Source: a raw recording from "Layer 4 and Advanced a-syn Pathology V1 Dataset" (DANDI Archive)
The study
Alpha-synuclein preformed fibrils, which seed Lewy-like aggregates, were injected into mouse primary visual cortex (V1), and neuronal calcium was imaged there in vivo to follow activity in layer 4 (3-6 months after injection) and at an advanced stage of pathology in another mouse line (11-13 months).

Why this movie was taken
It is one of many runs in the collection, a spontaneous activity run at 6 months in a live Scnn1a-Cre:GCaMP8s mouse. The file does not say whether this mouse got fibrils or was a control. GCaMP8s, mainly in layer 4 excitatory neurons, brightens when they fire; it does not label aggregates. Left: two-photon fluorescence at fixed contrast. Right: same field, rise above each pixel's 30th percentile in this clip (dF/F, black 0%, white +72%), so decreases below that baseline are not shown; fine speckle is noise and embossed edges are tissue motion. Raw imaging was 10 Hz; 4 raw frames are averaged per movie frame (0.4 s apart). The clip is 59.6 s, raw frames 340-939 of 3000, rigidly aligned (shifts up to 5 px) and smoothed. Bleaching is not corrected. Spatial scale and depth are not given. No stimulus times are recorded.

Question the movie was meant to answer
What spontaneous calcium activity, if any, do the labelled V1 neurons show, and how is it distributed across cells and time?

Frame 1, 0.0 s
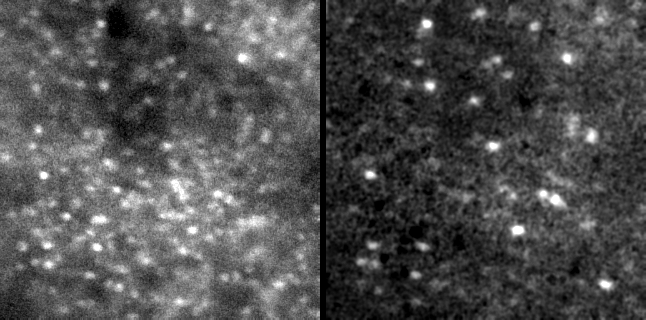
The system is a network of excitatory neurons in the visual cortex of a living mouse, mainly layer 4 cells, which in V1 receive strong input from the visual thalamus, excite one another and pass signals on to the upper layers. When one of these cells fires, calcium enters through voltage-gated channels and binds GCaMP8s, which brightens within a fraction of a second and fades more slowly, with a half-decay of about 0.14 s in mouse V1 (PMC10060165), so each frame blends current and very recent spiking. The run asks which cells fire without a recorded stimulus, and whether singly or together. Seeded alpha-synuclein could alter this by disturbing synapses or excitability, but this mouse's treatment is unknown and aggregates are unlabelled.

Activity is already under way, both in single cells and across the field. Roughly thirty compact, soma-like spots stand clearly above their surroundings, scattered among many labelled cells that do not. Two adjacent neurons are raised together, one with a short extension that may be a process or an overlapping cell. The surrounding neuropil is itself raised by about 15% over most of the field, more strongly on the right, so many fine processes are probably active too. Uncorrected bleaching could lift early values slightly, but would not select individual cells so sharply. The dark zone in the raw fluorescence is probably the shadow of a blood vessel.

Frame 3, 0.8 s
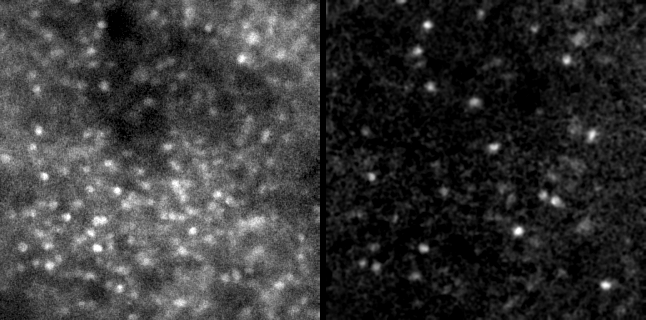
The network is coming down from a weak, shared elevation, while a subset of neurons keeps raised calcium. The diffuse signal between the cells falls across nearly the whole field, from about 12% to 5% above baseline between 0.4 and 0.8 s. This may reflect fading activity in many fine dendrites and axons, but a small shift in focus could contribute, because dark patches beside raised spots in the lower field also disappear.

Many of the raised somata dim but stay above baseline, including the adjacent pair, as expected if firing has slowed and calcium is being pumped out and released from GCaMP8s. The indicator usually loses half its signal in about 0.14 s in V1 (PMC10060165), so the strongest cells, still bright 0.8 s on, are probably still spiking. Against this decline, a cell beside the vessel shadow brightens, and a broader spot near the upper right stands out more from its surroundings by 0.8 s. These are probably new firing, suggesting that cells do not all follow the shared decline.

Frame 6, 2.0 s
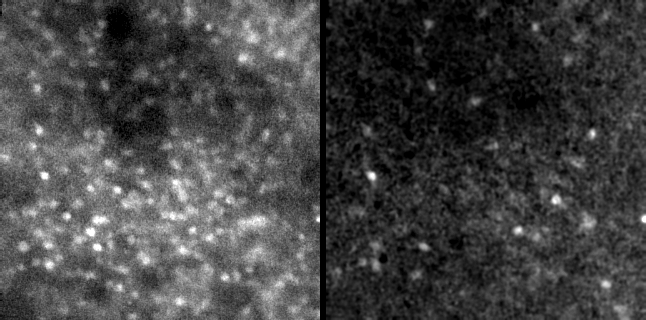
Activity passes from one set of neurons to another rather than ending together. Most cells raised at 0.8 s lose calcium over the next 1.2 s, including the cell beside the vessel shadow and the broader upper-right spot, so their earlier rises were brief. Steady decline fits calcium clearance after firing slows. The adjacent pair separates: one partner sinks toward baseline while the other stays raised, probably through continued spiking, so their shared elevation did not mean lasting co-activity.

Against this decline, a neuron at the left climbs through 1.6 s and remains high, consistent with a fresh burst. A cell next to the bright lower-central one rises more weakly and then starts to fade. The bright spot appearing at the right border may be firing, or a cell shifted into view.

Diffuse neuropil signal partly returns, mainly in the lower and right field. This could be renewed weak population input, but small dark patches reappear beside lower-left cells, so a focus shift may contribute.

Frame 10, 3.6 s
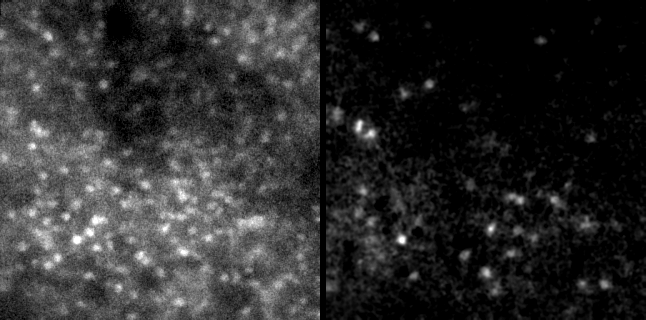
The network goes through a brief shared upswing and then quiets, while separate small groups of neurons keep their own timing. At 2.4 s diffuse neuropil signal rises across the field to about 17% above baseline, slightly more than at the start, as two touching cells at centre-right, another below them and one near the top brighten. This coincidence favours renewed population input over a focus shift alone. These cells dim over about a second, but for the touching pair most of that is the falling background: both still stand well above their surroundings at 3.6 s, probably through continued spiking.

A tight cluster at the left starts later, building from 2.4 to 2.8 s and staying high, probably with continued spiking. The neuron below it that burst at 1.6 s is back near baseline by 2.8 s.

By 3.6 s neuropil drops sharply, mostly in the upper and right field, yet many somata remain raised. Reduced input is likely, though axial motion could add to it. A lower-left cell brightens at 3.6 s, but dark patches beside it make displacement possible; the right-border spot's disappearance is similarly ambiguous.

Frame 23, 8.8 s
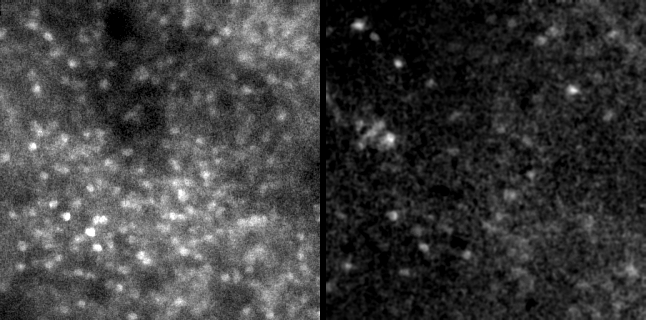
The network sinks into a quiet spell of about two seconds, then shared signal returns in two separate steps while a few neurons fire on their own schedules. A partial return at 4.0 s comes with smeared somata and dark patches, so motion contributes there. Neuropil then stays near baseline from 4.4 to 6.4 s, and most lower-field somata fade by 5.2 s, including the lower-left cell. Yet one centre-right neuron strengthens to 5.6 s and fades only slowly over the next three seconds, a second just beside it bursts at about 6.0 s, and an upper-left neuron stays high from 4.0 s onward. Such elevation far outlasts GCaMP8s's usual decay, so these cells probably keep spiking without strong shared drive.

Another upper-left neuron, closer to the vessel shadow, flares within 0.8 s to a peak at 6.8 s and declines over the next two to three seconds. The left cluster also stays active, but its strongest signal moves among neighbouring cells, ending in one on its inner edge at 8.8 s. Shared local input or mutual excitation could explain this relay.

Neuropil rises at 6.8 s, first mostly in the lower field, sinks again by 8.4 s, then jumps at 8.8 s, most strongly on the right, where an upper-right neuron already raised since about 7 s brightens sharply. Population input probably waxes and wanes.

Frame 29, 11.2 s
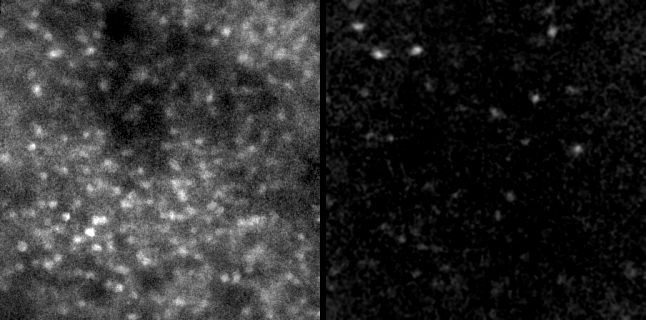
The network recruits a new scattered ensemble as the left cluster falls silent. The diffuse rise seen at 8.8 s spreads further by 9.2 s, and over the next 0.8 s several upper- and centre-right neurons and a further upper-left neuron brighten, most of them peaking near 10.0 s. Shared input probably helped recruit them, but the selectivity suggests each cell's own synapses or excitability decide whether it fires. Lower-field neuropil already falls by 10.0 s, so the drive differs between regions.

The left cluster fades steadily from 9.2 s and is near baseline by 10.4 s, as expected when firing stops and calcium is cleared. The upper-right neuron that flared at 8.8 s dips, brightens again with the ensemble at 10.0 s and is low by 11.2 s, whereas several of the new ensemble decay more slowly, probably with continued spiking.

At 10.8 s the neuropil returns over the whole field, then drops almost everywhere within 0.4 s. Somata keep their sharpness and contrast through this drop, so reduced input is more likely than tissue motion. Another upper-left neuron, nearer the vessel shadow, begins to rise at 10.8 s and keeps climbing against the fall, probably by firing.

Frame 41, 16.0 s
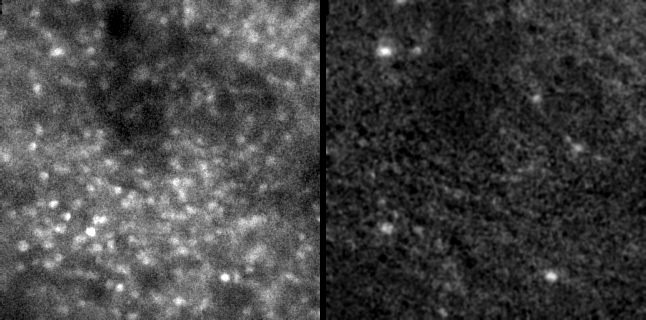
The network's shared signal swings repeatedly, while a few neurons stay active through every dip. Neuropil keeps falling to 12.0 s, rises across the field at 12.4-12.8 s, collapses at 13.2 s, returns at 13.6 s and sinks again by 15.2 s. Somata stay sharp through these swings, which fits waxing and waning population input better than changes of focus.

The centre-right neuron and two upper-left neurons, including the one that began at 10.8 s, remain raised even when the background is near baseline, probably by continued spiking. By contrast, the first upper-left neuron, active for about eight seconds, fades by about 12.4 s, and much of the scattered ensemble dims too. Two lower-left neurons brighten together at 12.8 s, but one soon falls while the other persists, another brief co-activation.

At 16.0 s neuropil rises again and a lower-right neuron, weakly raised since about 13.6 s, flares, probably with a fresh burst. An upper-left spot also brightens sharply, but slightly displaced, so an adjoining cell may be firing. Streaked background there warns that motion contributes.

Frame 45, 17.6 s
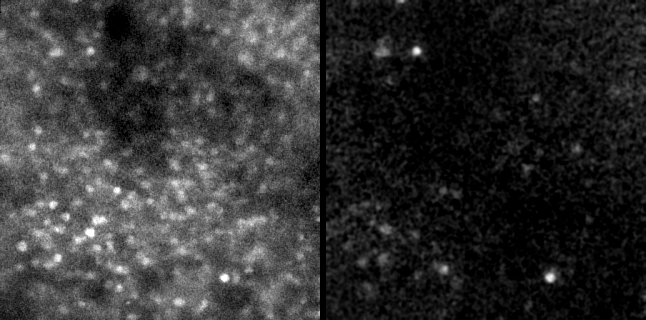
The network's shared signal sinks again while firing moves between individual neurons. Neuropil fades almost everywhere by 17.6 s, apart from a weak lower-left rise at 17.2 s, so shared input is probably waning, although a slow focus change could add to the fall.

The upper-left neuron that flared at 16.0 s stays raised once the streaking clears at 16.4 s, which favours real firing over motion, then fades over about a second as calcium is cleared. Its neighbour toward the vessel shadow, only weakly raised until 16.8 s, climbs at 17.2 s and brightens sharply at 17.6 s against the falling background. That is probably a fresh burst driven by its own inputs.

In the lower left, one neuron peaks at 16.4-16.8 s and has dropped by 17.2 s, just as another further down brightens, then itself dims. This order could be relay or coincidence. The lower-right neuron stays high throughout, longer than a single brief burst should last, suggesting repeated spiking.

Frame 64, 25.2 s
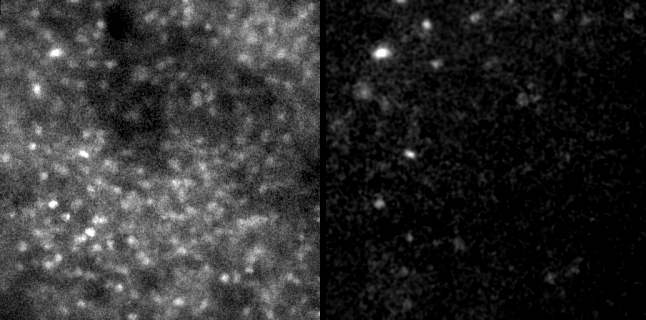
The network goes through one more shared upswing, then activity narrows to a few neurons on the left. Neuropil rises across the field by 18.8 s, is still raised at 20.0 s and sinks to a low at 23.6-24.0 s, mostly in the lower and right field, consistent with population input arriving and waning. A brief, mainly upper-field return at 24.4-24.8 s has largely gone by 25.2 s. Only around 18.4 s do somata blur enough to suggest motion.

During the upswing different cells respond at different times: an upper-right neuron is raised at 18.8 s, a lower-left neuron bursts at 19.2 s and stays strong for about two seconds, and two neighbours at upper centre-right are strongest at 20.0-20.4 s. The lower-right neuron is past its peak but still clearly raised at 20.0 s, and fades gradually over the next few seconds, so its long firing bout tapers rather than stops. The lower-left neuron also declines slowly to 25.2 s, suggesting continued weaker spiking.

As the background falls, the upper-left neuron that flared at 16.0 s and never fell silent climbs steeply at 23.2 s and stays strong to 25.2 s, and a mid-left neuron flares in the same frame. Both probably burst on their own inputs or on a local input they share.

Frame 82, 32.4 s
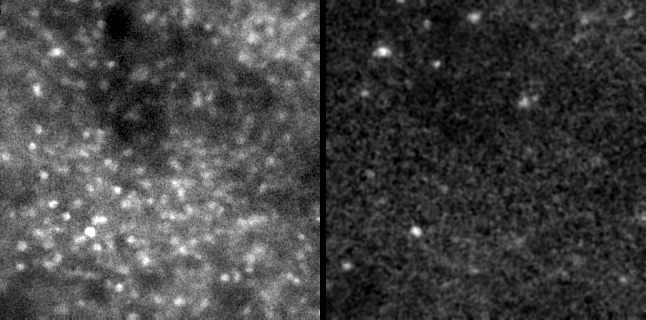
The network stays mostly quiet in its shared signal while small groups of neurons take turns firing. Apart from a field-wide pulse at 26.0 s that is largely gone in 0.4 s, the neuropil is low to 28.0 s, yet several cells near the top and two at upper centre-right brighten, joined by a third touching neighbour by 28.8 s. This trio then fades unevenly, suggesting shared local input or mutual excitation followed by separate decays.

In the lower left, three neurons flare in succession: one at 28.8 s, with weak neuropil signal around it, another from 29.2 s that peaks at 29.6 s, and a third, the field's brightest cell in raw fluorescence, that appears at 30.4 s and peaks at 31.6 s. The first two dim within about 1.2 s of their peaks, fitting brief bursts and calcium clearance. The order could be relay or coincidence.

The upper-left neuron stays raised throughout, weakest at 31.6 s, probably through repeated spiking, while the mid-left one declines by 30.0 s. A neuropil rise begins in the lower right at 31.6 s and by 32.4 s spreads almost everywhere. Somata keep their sharpness, so population input is a more likely source than a focus change.

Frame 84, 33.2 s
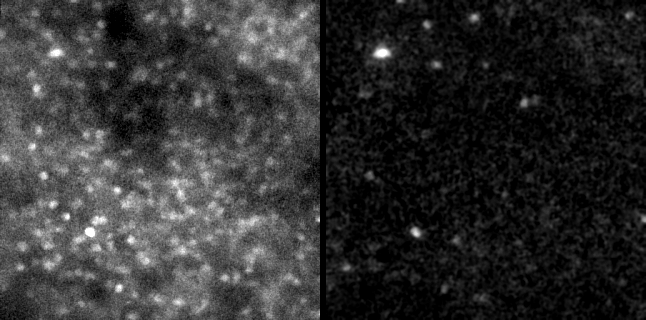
The shared signal collapses almost as soon as it appeared, while the most active neurons carry on without it. The diffuse neuropil rise seen at 32.4 s, about 11% above baseline, is mostly gone by 32.8 s and stays low at 33.2 s, so it was a brief pulse. GCaMP8s can follow such a pulse, and the somata stay as sharp and as contrasted as before, so short-lived population input fits better than a focus shift, although its source is not seen.

Against this fall, the upper-left neuron brightens sharply at 32.8 s and holds through 33.2 s. Calcium left over from earlier firing would decay, so it is probably spiking faster, extending a bout that strengthened around 23 s. The brightest lower-left neuron stays strong, then dims slightly, while the cell to its right that flared at 29.6 s keeps a weak elevation, perhaps firing a few spikes. The upper centre-right group continues to fade as calcium clears. A spot at the right border brightens at 33.2 s, but a cell shifting into view could explain it.

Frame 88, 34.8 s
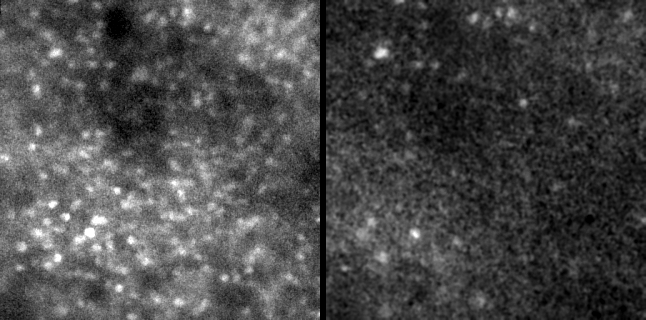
The network goes through one short field-wide pulse, falls near silence, then starts another, while a lower-left neuron bursts again. At 33.6 s neuropil rises over the whole field to about 10% above baseline and is gone by 34.0 s. In the same step the weakly raised cell beside the active lower-left neuron brightens sharply, then declines through 34.4 s, and by 34.8 s it is hard to separate from the rising background. It had already flared at 29.6 s, so this is probably a second short burst followed by calcium clearance, perhaps triggered by the shared input.

The upper-left neuron stays near its peak to 33.6 s and dims from 34.0 s but stays well above baseline, so its firing has probably slowed rather than stopped. The upper centre-right group keeps fading.

From its low at 34.0 s, neuropil climbs through 34.4 s to about 13% at 34.8 s, most strongly in the lower left. Several somata there and a small group near the top brighten in the same step. This uneven, cell-selective pattern, with somata still sharp, favours renewed shared input with local recruitment over a uniform focus change, but one peak frame cannot show whether it will last.

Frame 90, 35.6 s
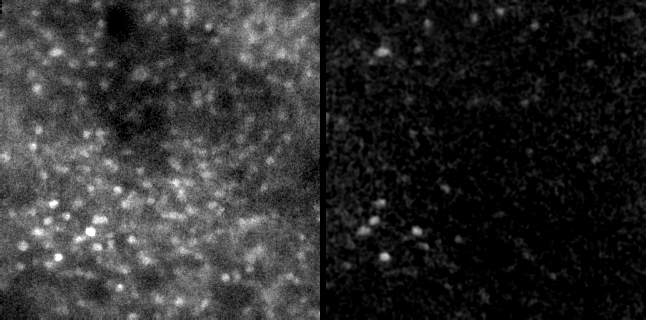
The network's shared signal collapses again, but a local group of lower-left neurons fires through the fall. The neuropil rise seen at 34.8 s is already fading at 35.2 s and is almost gone by 35.6 s, most completely in the lower and right field, so the upswing was only a brief pulse. Somata lose little contrast or sharpness meanwhile, so waning population input is its likelier source, although a slight displacement of cells at 35.6 s leaves room for some motion.

Two neighbouring lower-left neurons and another below them, weakly raised at 34.8 s, brighten sharply by 35.2 s and remain raised, while one just above the pair strengthens against its surroundings by 35.6 s. Opposite changes in cells and background favour real bursts. Shared local input or mutual excitation could explain this grouping. The already active neuron to their right changes little. The upper-left neuron weakens further, and the small group near the top also fades, as expected when firing slows and calcium is cleared.

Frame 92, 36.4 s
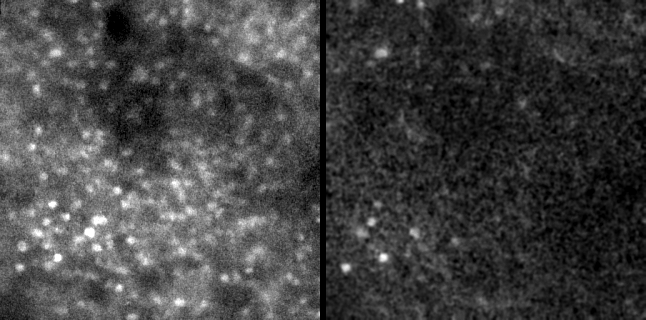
The lower-left group stops acting as a unit: its neurons now follow separate courses, and firing reaches a further cell. A neuron at the group's outer edge, barely raised at 35.6 s, climbs at 36.0 s and is bright by 36.4 s, probably with a fresh burst. It starts while the surrounding neuropil is still low, so a rising background cannot explain it. The lowest neuron stays strong, probably still spiking, while the one above the touching pair fades and the pair's outer partner weakens, as expected when firing slows and calcium is cleared. Outward relay is possible, but one late cell cannot separate it from independent input.

Neuropil sinks further at 36.0 s, mostly on the right, then rises almost everywhere within 0.4 s, most in the lower left and also in the vessel shadow. Cells move by less than a pixel and stay as sharp as before, so a new pulse of population input is more likely than a focus shift. The upper-left neuron remains raised, suggesting some continued spiking.

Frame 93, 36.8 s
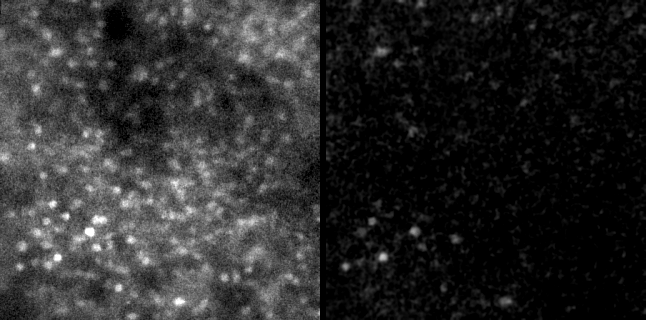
The lower-left neurons keep firing on separate courses while the shared signal collapses. Neuropil falls almost everywhere within 0.4 s, including the vessel shadow, so the rise at 36.4 s was a single brief pulse. Somata neither blur nor lose contrast as it goes, and the diffuse light changes while they do not, so a short burst of activity in many fine processes remains the best reading, though its evenness leaves its source open.

The outer-edge neuron dims by more than the background drop alone would suggest, so its burst was probably short and calcium is already being cleared. The lowest neuron loses only a little more than its surroundings, consistent with a small change in its own firing. The neuron to the group's right holds its brightness above the background, and a weaker cell beyond it stays visible; both probably still spike. A lower-central neuron rises weakly, perhaps with a few spikes. The touching pair and the upper-left neuron dim, although the lost background accounts for part of this.

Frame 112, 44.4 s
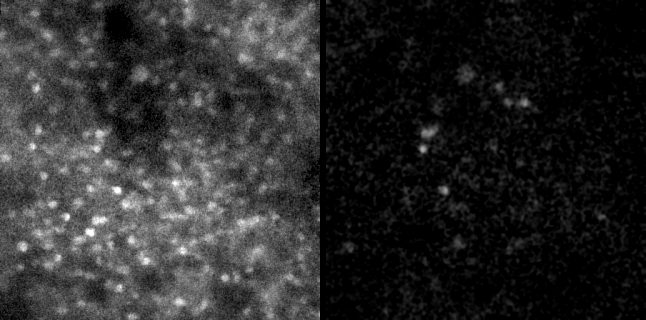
The network's firing moves from the lower-left ensemble to neurons around the vessel shadow and upper centre, while shared signal stays mostly low. Most of the lower-left group is near baseline by 39.2 s, and the upper-left neuron's long bout trails off between 36.8 and 39.2 s, fitting calcium clearance as firing stops. A few lower-left neurons rise weakly again around 40.8 s, then largely fade. Neuropil rises almost everywhere at 37.6-38.4 s but is gone by 38.8 s, and a second pulse at 42.8 s lasts a single frame; brief shared input could explain both.

Just after the neuropil's low at 40.0 s, a broad spot in the vessel shadow brightens by 40.8 s and lasts beyond 43 s, probably through repeated spiking in a cell or overlapping cells. Two upper-centre neurons and one at the shadow's edge join with the 42.8 s pulse. The upper-centre ones dim as their neighbour strengthens at 44.0-44.4 s. A brighter neighbour of the shadow-edge cell joins at 44.0 s, with another just below by 44.4 s. Shared local input or relay could link them. One neuron further below flares at 37.6-38.0 s, quiets by 40.0 s, and flares again at 44.0 s, suggesting two separate bursts.

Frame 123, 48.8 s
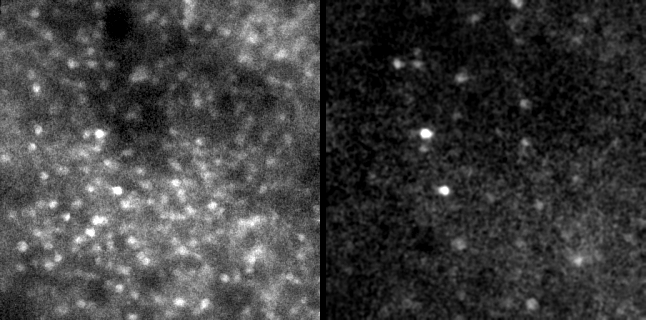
The network's shared signal drops close to baseline and then rebounds unevenly, while one neuron below the vessel shadow fires through both phases. That neuron stays raised from 44.4 s and is brightest at 46.0 and 48.4-48.8 s, so its second burst has become a sustained bout, probably of repeated spiking.

Two centre-right neurons brighten together during a weak neuropil rise at 46.0 s. One dims within 0.4 s and brightens again at 46.8 s, the other declines more slowly, suggesting shared input with different firing afterwards. The upper-centre trio mostly fades as calcium clears.

Neuropil sinks to near zero by 48.0 s without blurring the somata, so waning input is a likelier cause than motion. By 48.8 s it rises most strongly in the lower right, around a brightening soma, and least around the vessel shadow. This regional pattern favours local synaptic and dendritic activity over a uniform focus change. The brighter of the two shadow-edge neurons, weak since about 46 s, begins climbing at 47.2 s and flares in the last two steps, and two upper-left neurons brighten by 48.8 s, probably with fresh bursts.

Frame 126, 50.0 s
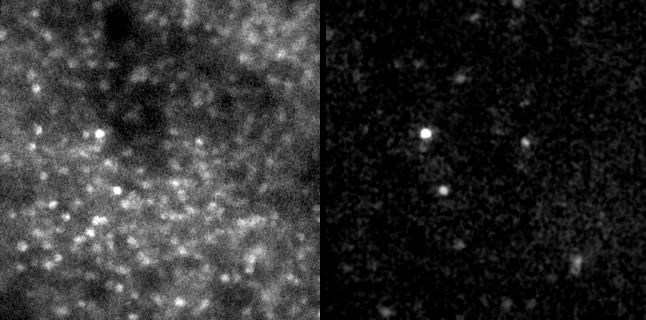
The network's shared signal falls unevenly to near baseline, leaving a few neurons firing on their own courses. The lower-right neuropil rise loses about a third of its strength within 0.4 s, evens out into a field-wide pulse at 49.6 s, and the background is almost dark by 50.0 s. The regional upswing was therefore brief. A soma just beside the one within it rises by 50.0 s, changing the outline of the bright spot, so local input may still be recruiting cells there.

The shadow-edge neuron stays strongly raised throughout, so its flare has become a bout of probably repeated spiking. The neuron below the shadow also stays strong, with some dimming at 50.0 s as the background drops. The two upper-left neurons fade over about a second, as expected for calcium clearance after short bursts. Against its surroundings, a weakly raised centre-right neuron brightens sharply at 49.6 s and dims only slightly afterwards, probably after a fresh burst driven by its own inputs or by the same pulse.

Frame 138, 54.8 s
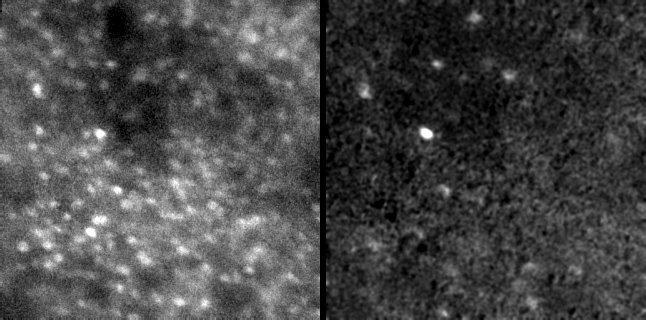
The network stays sparse between brief shared pulses, with a few neurons around the vessel shadow and upper field firing on their own courses. Neuropil rises across the field at 50.8 and again at 53.6 s, each time falling within 0.4 s. The shadow-edge neuron remains strongly raised throughout, probably by repeated spiking. A neighbour just below it joins at 50.4 s, peaks at 50.8 s and then fades slowly, so any shared local drive did not sustain both. The neuron below the shadow brightens again at 50.8 and 51.6 s before declining, so its bout continues with fresh firing.

Through the neuropil low at 52.4 s, a neuron near the top stays raised. An upper centre-right neuron brightens by 53.2 s and an upper-left one strengthens at 53.6 s, probably on their own inputs. The centre-right neuron fades by 52.4 s, fitting calcium clearance.

The brightest lower-left neuron and the lower-right soma flare at 54.0 s, with weak neuropil nearby, and both are already fading at 54.4 s, so these bursts were short. By 54.8 s neuropil rises almost everywhere, but smeared somata and dark patches show that motion contributes, alongside any population input.

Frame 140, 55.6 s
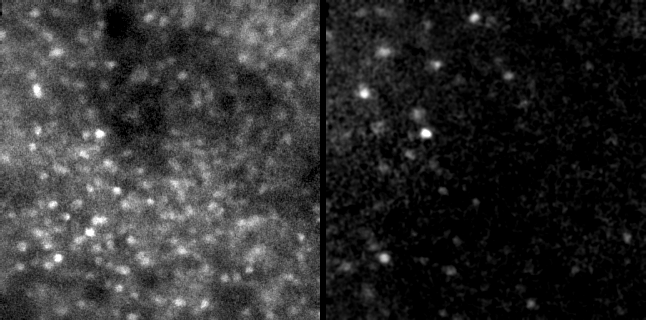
The network's shared signal collapses again while firing concentrates in a few neurons on the left. Neuropil falls in two steps to near baseline by 55.6 s, most completely in the right and lower field, with a weak remnant at the left. The rise at 54.8 s was therefore another brief pulse. Waning input could produce this uneven fall, but somata sharpen as it happens, so recovery from motion or a focus shift probably contributes.

Against the fall, a lower-left neuron brightens sharply at 55.2 s and stays high at 55.6 s. An upper-left neuron already active strengthens over the same interval, and a second one joins it by 55.6 s, at the place of the neuron with the long bout earlier in the run. These are probably fresh bursts on the cells' own inputs. A weaker spot appears just above the shadow-edge neuron, which remains strongly raised, extending its bout of probably repeated spiking. The neuron below the shadow nearly fades, as expected for calcium clearance. Lower-right somata also sink to near baseline, in line with the short flare there at 54.0 s.

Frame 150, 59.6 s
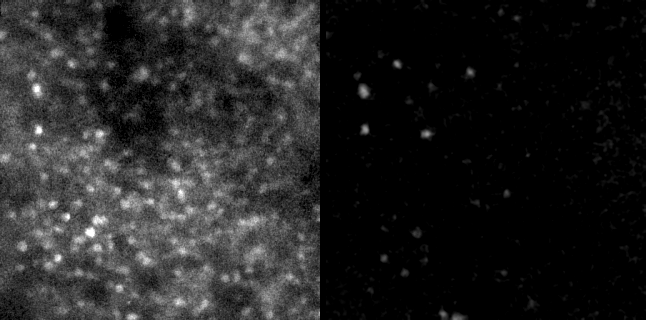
The network ends the clip in a deep shared low, with firing confined to a few neurons that turn over singly. Neuropil is near zero by 56.4 s and deepest at 56.8 s, about 17% below its usual level in the raw fluorescence, and returns weakly from 58.4 to 59.2 s, mostly in the upper and right field before evening out, then falls again. Waning input is likely, though a slight focus shift and uncorrected bleaching, at most about 5% over the run, could lower these late values.

The second upper-left neuron and most upper-field cells fade by 56.4 s, while the first upper-left neuron dims, stays raised and strengthens again by 59.2 s, probably still spiking. The lower-left neuron peaks at 56.0 s and fades slowly from 56.4 s, whereas a weaker neighbour that appeared at 56.0 s holds to about 58.4 s before fading, so the two do not share one course. The shadow-edge neuron's roughly 11 s bout weakens unevenly without ending.

A mid-left neuron, faint from 56.8 s, flares at 58.8 s and then dims, probably a fresh burst. An upper-centre neuron brightens from 58.8 s and an upper-left one by 59.6 s, so sparse, largely independent firing continues.

